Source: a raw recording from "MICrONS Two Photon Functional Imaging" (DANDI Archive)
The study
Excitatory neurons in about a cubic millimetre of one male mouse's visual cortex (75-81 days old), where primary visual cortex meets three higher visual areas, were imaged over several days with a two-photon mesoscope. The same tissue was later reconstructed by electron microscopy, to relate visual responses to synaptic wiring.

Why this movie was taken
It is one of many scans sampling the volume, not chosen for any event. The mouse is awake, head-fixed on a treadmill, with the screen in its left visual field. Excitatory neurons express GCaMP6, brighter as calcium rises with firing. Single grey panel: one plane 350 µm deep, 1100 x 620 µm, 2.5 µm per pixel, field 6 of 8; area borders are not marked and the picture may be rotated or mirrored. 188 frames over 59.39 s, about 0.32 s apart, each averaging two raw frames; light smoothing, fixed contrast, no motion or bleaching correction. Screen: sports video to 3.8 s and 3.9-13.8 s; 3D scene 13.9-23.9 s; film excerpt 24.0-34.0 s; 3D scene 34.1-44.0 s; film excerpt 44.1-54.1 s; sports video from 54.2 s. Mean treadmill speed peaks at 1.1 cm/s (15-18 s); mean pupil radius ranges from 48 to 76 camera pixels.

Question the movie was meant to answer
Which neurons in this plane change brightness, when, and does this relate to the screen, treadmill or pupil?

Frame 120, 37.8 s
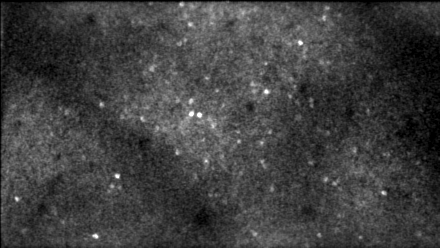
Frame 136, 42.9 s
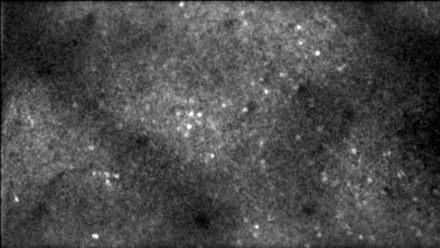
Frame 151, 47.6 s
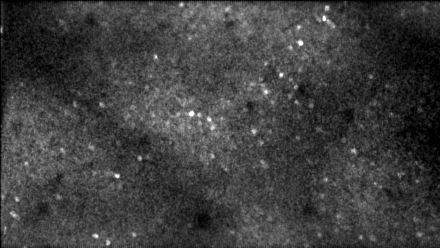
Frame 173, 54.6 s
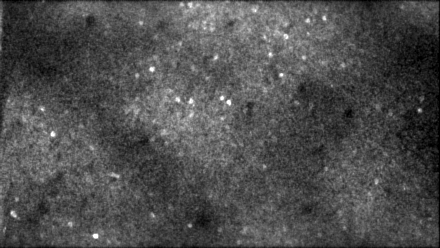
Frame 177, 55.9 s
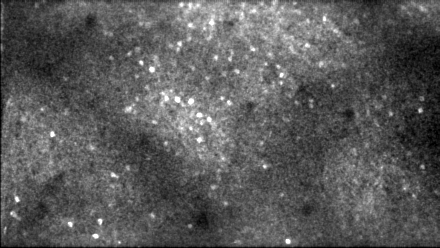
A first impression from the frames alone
The row of active sources may be a beaded process rather than several neurons. Seen: four or five small sources over about 60 µm light up in a nearly straight row at 42.2-43.8 s. By 45.7-47.6 s the signal resembles a tapering streak joined to the end soma, and at 50.8 s a thin, gently curved line remains while the soma is weak. This weakens the notes' reading of separate neurons: the spots are smaller and closer together than most somata here. Inference: a dendrite in the imaging plane, with calcium at several sites, possibly partly independent of the soma signal. A row of small somata, or processes of several cells, remains possible.

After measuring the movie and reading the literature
A lit row is not one beaded branch
A row of five spots that looked like one beaded nerve branch is not a single unit, because three of the five spots each light up without the others, while the two dimmer left-hand spots could still be separate cells or a short process.

The test that would decide this, matching to electron microscopy, could not be run, and one 59 s excerpt supplies all the events. The reader saw a row light up beside a bright cell, merge into a streak and fade to a line, and suggested one beaded dendrite.

The row is real: five spots over about 58 µm, above noise, with drift at most 0.15 px. The isolated spots are not small: A is 9.0 x 10.8 µm across against medians of 8.6 x 10.8 µm for 360 sources. B is elongated. The streak and the line are mixtures of the same spots; averaging and coarse pixels help D and E merge.

Timing rules out one unit. E's strongest firing, +0.73, leaves the other four at or below baseline. In 47 windows, all 3 of 3 pairs among C, D and E dissociate both ways: C without E 4 and the reverse 10, D without E 2 and 8, C without D 6 and 4. So 3 of 5 spots are distinct sources, most simply neurons; that they are somata is inferred.

The left part is weaker. A is never on while B, C or E is off, and all 6 of its windows have E on. A and D also rise a little during E's plateau at 39.4-41 s. B is on without C in one window only. Correlations within the row are above typical for their distance (A-E 93rd percentile, B-C 91st), but A is tied more closely to F, off the row (r = 0.63, 98th percentile). Between B and C there is a signal that C alone does not produce. Its size relative to its neighbours is high but not unusual (87th percentile of 117 co-active pairs). Line fits could not settle it: injected lines were absorbed or confounded with spot shape. A short process through A and B is about 20% likely.

Two supports were dropped. The number of sources rising at 42 s, 84 of 736, is ordinary for this movie (median 88 elsewhere). The plane 10 µm shallower lacks the row, but too few sources match to count.

The source paper segments only somas and warns of out-of-plane fluorescence; no passage seen describes this. The nearest opened study finds dendritic branches strongly coupled, with about 3% branch-specific events, in sparsely labelled layer 5 cells (PMC6974354), an indirect argument against one process. What is left as new is only what A and B are. Cause and link to the film are untested. Interest is low.

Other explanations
1. One beaded dendrite of E carrying the whole row. Against: E's +0.73 at 34.6-39 s leaves A, B and D within 0.03 of zero and C at -0.09; 3 of 3 pairs among C, D, E dissociate both ways. For: A's 6 windows are all with E on. About 4%; would need many strictly local dendritic events.

2. A short in-plane process A-B or A-B-to-the-gap, from E, F or an unseen cell. For: A-B never shows A alone; B elongated; gap seed map runs A-B-C; gap signal follows B rather than C. Against: B is on without A in 2 windows (52% of nothing more), and the gap-to-peak ratio, 0.44, is within the range of 117 ordinary co-active pairs 17-23 µm apart (87th percentile). About 20%.

3. Motion, scan streak or blur from E: drift at most 0.15 px, and E alone at its brightest makes no streak. Below 2%.

4. Out-of-plane somata or processes supplying the dim spots, especially B: plausible, untested.

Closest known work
Nearest opened: PMC6974354 (passages): V1 layer 5 soma, trunk and tuft calcium; about 3% branch-specific events. Same: awake V1, soma versus dendrite. Differs: sparse label and identified branches, so only an indirect comparison.

PMC8815790 (opened, passages): neighbours, dendrites and background contaminate two-photon traces; same confusion, a method paper.

PMC4974656 (opened, passages): weak tuning similarity of nearby mouse V1 cells, length constant about 38 µm; an average, not a single event.

PMC11981939 (opened, passages): source; contamination warning only.

PMC8376248 (not opened, abstract): co-active ensembles in mouse visual cortex.

Left as new: nothing general; only the identity of A and B.

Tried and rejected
Field-wide co-activation as support: 84 of 736 sources rose between the windows, but other window pairs give a median of 88 (27-278) and 55 fell, so this was not special; dropped.

Line fits: an injected line was largely absorbed, or the line term (0.06-0.12 at frames 133-160) also appeared, at 0.047, when only E was lit; inconclusive. In the masked-gap fit a small positive residual (up to 0.035, bootstrap sd 0.004) remains at frames 154-160.

NMF: E, D and C appear as separate components, but A and B have none of their own.

Chance alignment: four-source rows 45 against 50±10, and 45 against 58±11 at 340 µm; five-source 8 against 8.1±3.1, and 5 against 8.4±3.4. The peak finder missed D, so this exact row may not be counted.

Projection and averaging: frames average two raw frames with 0.6 px smoothing and 2.5 µm pixels. This can blur neighbours into a streak (D-E) and hide a thin neurite, but cannot create the separate on and off times. The 59 s excerpt limits the number of events.

